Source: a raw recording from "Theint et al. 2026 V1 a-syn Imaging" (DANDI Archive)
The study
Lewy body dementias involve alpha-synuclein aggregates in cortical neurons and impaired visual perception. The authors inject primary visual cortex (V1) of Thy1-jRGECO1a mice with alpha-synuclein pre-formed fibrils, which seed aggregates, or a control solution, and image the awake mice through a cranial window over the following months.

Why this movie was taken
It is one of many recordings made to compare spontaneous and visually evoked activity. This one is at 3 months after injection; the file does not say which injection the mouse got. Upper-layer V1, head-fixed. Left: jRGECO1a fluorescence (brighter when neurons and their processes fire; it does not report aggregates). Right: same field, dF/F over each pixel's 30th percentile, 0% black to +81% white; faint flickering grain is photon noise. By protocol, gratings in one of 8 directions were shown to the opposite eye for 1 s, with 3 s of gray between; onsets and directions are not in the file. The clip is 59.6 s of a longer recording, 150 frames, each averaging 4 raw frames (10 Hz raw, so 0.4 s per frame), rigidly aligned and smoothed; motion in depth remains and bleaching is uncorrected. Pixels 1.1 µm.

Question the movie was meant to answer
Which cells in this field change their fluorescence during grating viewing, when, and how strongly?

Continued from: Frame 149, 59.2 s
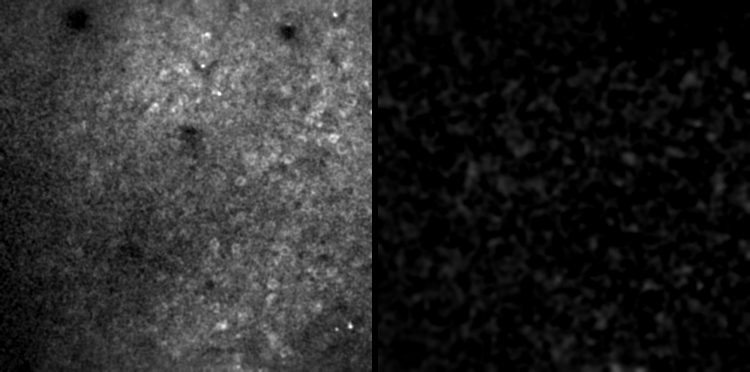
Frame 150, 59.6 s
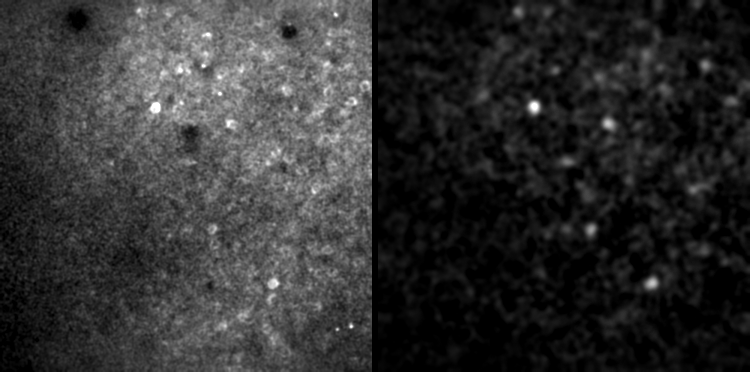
A sparse set of pyramidal neurons becomes active in the last frame, just as a response period ends. The soma just above the central vessel fills in raw fluorescence and reaches the top of the dF/F range, while one to its right and one in the lower field become strong and a few others rise weakly. The lower-field cell's ring was already visible at 59.2 s without a clear signal and now fills in place, as a burst loading the cytoplasm with calcium would do. The first two cells also fired together at 15.6 s, at the same point in the 4 s cycle.

The vessels, bright specks and resting rings keep their places, so local firing explains the change better than a new focal plane. The neuropil rises only slightly, mainly in the upper field. This comes when the edge-side cell and its partners regularly fall silent, so the burst could be spontaneous firing in gray or, for the two cells above and right of the vessel, a response to a grating ending. With no later frame to show clearance, neither can be settled here.

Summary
Pyramidal neurons in upper-layer V1 show two interleaved patterns of firing. Every 4.0 s, from 2.4 s to the end, a small set of somata comes on and stays raised for about three frames (1.2 s). Between these responses other cells fire, including an ensemble of about eight on the side away from the dim region. Its members rose together near 6.0, 25.2, 34.0, 38.0, 42.0 and 48.8 s, with pairwise correlations averaging 0.51. The 25.2 s burst was the strongest event of the clip, with at least six somata at the top of the dF/F range.

Calcium entry brightens jRGECO1a, and the signal halves in about 110 to 180 ms in these mice [PMC6181368], so a cell can go dark within one 0.4 s frame. The neuropil swung by up to about 20% between frames. The bright specks did not follow it and resting rings kept their pattern, so most appearances and losses are probably real firing rather than depth motion, although small depth shifts cannot be excluded.

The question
The movie answers this largely, although stimulus times are not in the file. The response windows (2.4 to 3.2 s, then every 4 s) fit the 1 s gratings, and the set of cells active in them changed from cycle to cycle and repeated after eight cycles (32 s), as eight directions shown in a fixed order would produce. The same test found no such repeat in two recordings of spontaneous activity, found it in two other grating recordings, and did not find it in a third.

Seven of about 240 candidate cells rose reliably in the windows. An edge-side cell rose in all 15, averaging +42% against +3% outside them. Other cells were selective. The soma below it averaged +72% and +78% in the windows at 10.4 and 42.4 s but about +10% in others, and a cell bordering the dim region preferred the same two. A lower-edge cell averaged +71% and +73% in the windows at 22.4 and 54.4 s and little in most others. About seven cells were reliably lower during the windows.

Exact onsets and the directions themselves remain inferred, and no aggregate effect can be read without the injection identity.

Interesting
1. The ensemble fired mostly in gray, and when it was active just before a response (6.0, 26.0, 34.0, 38.0 and 42.0 s) its mean signal fell in the next frame. Gratings may suppress it, as reported for V1 neurons inactivated by visual stimuli [PMC11015011]. Confidence is high that the group recurs and moderate for suppression, since some bursts also ended on their own. Varied gray intervals with recorded stimulus times would test it.

2. The neuropil was higher than in both neighbouring frames one frame before the somatic responses, in 13 of 15 cycles (2.0, 6.0, 10.0 s and so on, but not 18.0 or 30.0 s). It could be the first synaptic input to dendrites and axons, or anticipation of a regular stimulus. Confidence in the timing is moderate and in the cause low. Faster imaging with jittered onsets would help.

3. Three cells near the central vessel fired as responses ended: three at 15.6 s, two at 43.6 s and two at 59.6 s. They may respond to grating offset, but some also fired at other times. Confidence is low, and repeats across the full recording would test it.

